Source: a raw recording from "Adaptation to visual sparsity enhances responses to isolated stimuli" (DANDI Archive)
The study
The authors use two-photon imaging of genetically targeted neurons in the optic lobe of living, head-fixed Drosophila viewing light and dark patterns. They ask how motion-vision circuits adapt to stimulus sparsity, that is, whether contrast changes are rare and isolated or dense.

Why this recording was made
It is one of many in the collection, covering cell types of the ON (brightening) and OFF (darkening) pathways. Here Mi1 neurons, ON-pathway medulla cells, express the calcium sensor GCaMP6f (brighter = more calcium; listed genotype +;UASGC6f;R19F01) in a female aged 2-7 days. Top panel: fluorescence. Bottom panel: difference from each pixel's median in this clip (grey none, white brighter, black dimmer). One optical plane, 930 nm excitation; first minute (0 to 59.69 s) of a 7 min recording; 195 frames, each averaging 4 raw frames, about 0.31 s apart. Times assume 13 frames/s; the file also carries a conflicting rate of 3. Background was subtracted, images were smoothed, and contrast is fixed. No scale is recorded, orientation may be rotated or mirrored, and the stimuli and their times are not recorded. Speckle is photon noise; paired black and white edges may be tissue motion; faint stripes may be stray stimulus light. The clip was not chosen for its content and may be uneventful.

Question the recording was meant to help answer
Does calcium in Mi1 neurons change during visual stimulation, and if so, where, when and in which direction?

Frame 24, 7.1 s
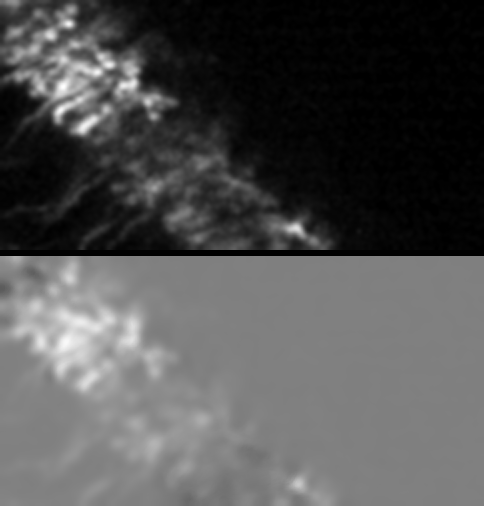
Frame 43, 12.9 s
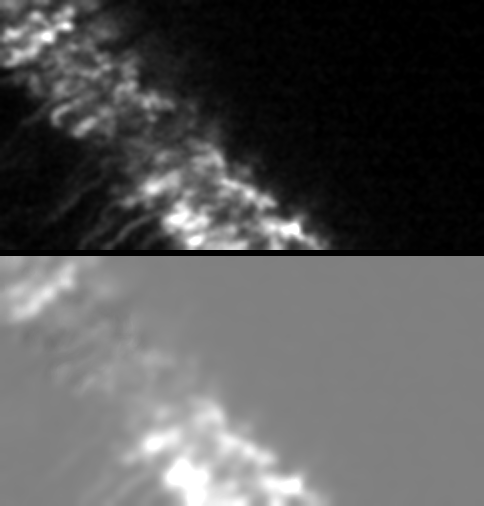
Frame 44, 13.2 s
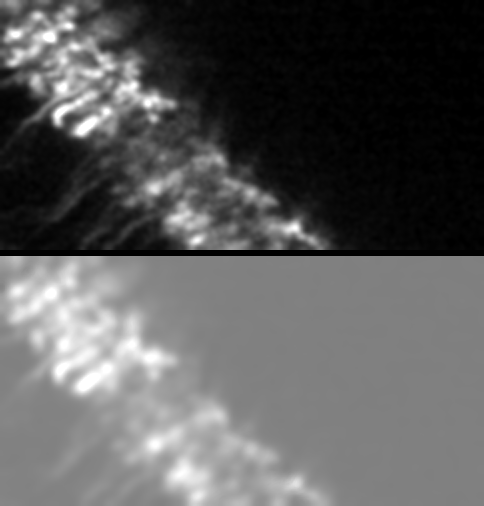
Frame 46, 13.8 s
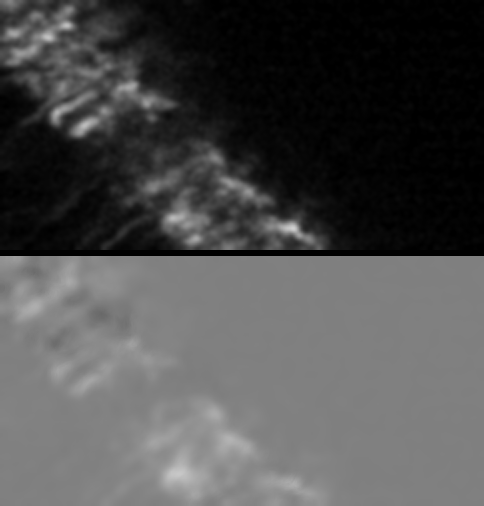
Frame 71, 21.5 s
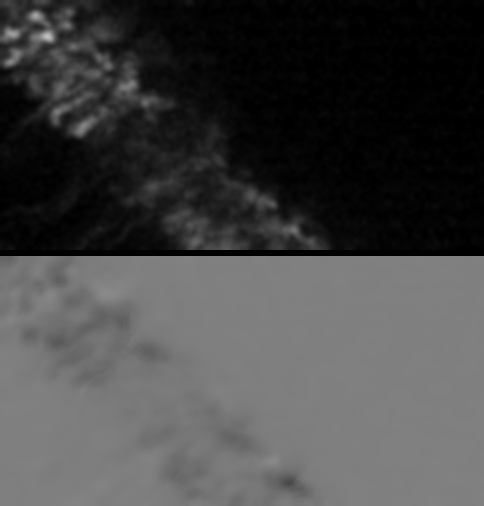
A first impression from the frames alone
The 'six-second' crossings are unevenly spaced: short and long gaps alternate with direction. Using the crossing times in the notes, the gaps run about 5.7, 6.8, 5.6, 6.4, 5.6, 6.7, 5.6, 6.3 s. The gap after a dense-to-tip pass is always the short one and the gap after a tip-to-dense pass always the long one; the notes describe only reversals about six seconds apart. Inference: a feature shuttling at constant speed passes any off-centre point with alternating gaps, so the imaged columns would view a place slightly nearer the turning point on the tip side. The geometry also predicts a shorter turn-around gap at the tip than at the outer dense end. The 32.0 to 37.2 s (tip side) and 31.7 to 37.8 s (dense side) peaks agree. This supports a reversing moving feature over flashes on a regular clock and may let each column be placed in visual space without the stimulus log.

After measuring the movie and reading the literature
Uneven crossing gaps fit opposite-direction stimulus sweeps
Waves of calcium cross these fly visual neurons at alternating short and long intervals, as expected if something on the screen sweeps alternately in two directions, and two other flies show nearly the same timetable.

What could not be tested comes first: there is no stimulus log, no unaveraged recording and no later minutes, so the cause on the screen is inferred.

Mi1 cells form an ordered map: neighbouring cells look at neighbouring points. A moving feature should send a wave of calcium along the band, in a direction set by its motion.

The first reader's timing is right. Nine waves cross between 7.5 and 56.2 s, alternating in direction. At mid-band, 8 of 8 gaps follow the claimed order, averaging 5.75 s after a dense-to-tip wave and 6.43 s after the return. The geometric prediction also holds: the short gap shrinks from 6.23 to 5.13 s towards the tip as the long one grows from 5.81 to 7.03 s. At the extreme dense end the order is equal or reversed, in 3 of 20 bins, as the geometry requires. Two earlier events light the band almost at once, so the measure separates flashes from sweeps.

The pattern follows a timetable shared between flies. Two other Mi1 recordings from time zero show the same nine waves within about 0.35 s. Across the three flies 24 of 24 gaps are ordered the same way. A third fly, imaged later in its session, adds two usable gaps, 7.02 and 5.38 s.

The interpretation needs trimming. Simultaneous flashes are rejected, but one shuttling feature is not required: separate sweeps from alternate sides on a regular clock give identical gaps. Favouring separate sweeps, every second forward/reverse pair arrives 0.14-0.36 s late, in both directions, in 12 of 12 contrasts across three flies. This explains why the long gaps themselves alternate (6.70, 6.25, 6.63, 6.16 s). Averaging four raw frames cannot explain it: 400 zero-lag simulations never exceeded 0.07 s. A delay equal in sign for both directions concerns time, not place. Light bars then dark bars, with Mi1 answering the dark bar's trailing edge, is the simplest reading, but polarity is untested.

Measurements against this: the late pairs are clearly weaker only in this fly, and in rec_16123922 the late reverse waves are larger. Half-rise slopes are noisy for weak waves. Between flies, forward and reverse times do not always shift oppositely, so the mean asymmetry may include unequal trial timing as well as viewing position. Columns can therefore be placed relative to one another, not absolutely.

The record's abstract is compatible with this, but the source paper could not be opened. The nearest opened paper, PMC13211874, images Mi1 and uses moving bars for other cells. What remains is ordinary stimulus geometry, plus a small repeatable delay worth checking against the log.

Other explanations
1) One feature shuttling at constant speed (the first reader's picture), about 20%. For: the gap geometry fits equally well; the gaps cannot separate it from sweeps on a regular clock. Against: the alternating lag. A speed argument (crossing in about 0.5 s implies a path of about 12 band lengths) needs a column count, and my column spacing was inconsistent between movies, so I give it little weight.
2) Simultaneous flashes on a clock, below 2%. Slopes alternate, while the events at 0.3 and 4.4 s show what simultaneous responses look like.
3) Unequal trial timing adding to the mean asymmetry. Not excluded: it cannot produce the change along the band, but it would move the equal-gap point. A pure position shift should move forward and reverse times oppositely between flies. rec_16123922 instead runs later in both (about +0.24 and +0.15 s), against a pure position account; rec_16123867 runs later forward and slightly earlier in reverse, for it.
4) Averaging, tissue motion or internal rhythm, below 2%. Four hundred zero-lag simulations with random frame phase gave at most 0.066 s and never four lags of 0.15 s or more. A timetable shared between flies argues against motion and internal rhythm.
5) Lagging pairs are the same polarity at lower contrast. Not excluded, but the larger lagging responses in rec_16123922 count against it.

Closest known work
Nearest opened: PMC13211874 (passages), two-photon GCaMP6f imaging of Mi1 with flashes and noise bars; separate 5-degree bright and dark bars at 20 degrees/s in eight directions for T4/T5. Same: cell, sensor, moving bars of both polarities in the study. Differs: pseudo-random directions, bars not shown to Mi1 in the passages read, no crossing-gap analysis. Left as new: only the gap pattern and lag in these recordings, both expected from a stimulus schedule.
PMC6845231 (passages): Mi1 as ON-selective to flashes; moving edges for T4/T5; no Mi1 sweep timing in the passages read.
PMC8371135 (passages): contrast opponency in the OFF pathway; no sweep timing in the passages read.
PMC8658541 (a passage): receptive-field tomography in mammals; differing response latencies, not this asymmetry.
Opposite-direction sweeps to cancel delay in retinotopic maps (Kalatsky and Stryker) is the nearest principle but is recalled; a check did not return it.

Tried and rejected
Flashes (slopes). Averaging bias. Saturation and repeated frames. Chance alternation (depends on the assumed jitter). Column counting to calibrate degrees failed. In a check, rec_16123867 was measured on 10 of 20 bins picked by eye; a check repeated it on all bins, 18 usable for both gaps, with the same result. The first crossing of rec_16123839 was dropped as cut by the clip start. 'Strong/weak pairs' as a general description was withdrawn. Absolute placement of columns in visual space is unsafe without the log.

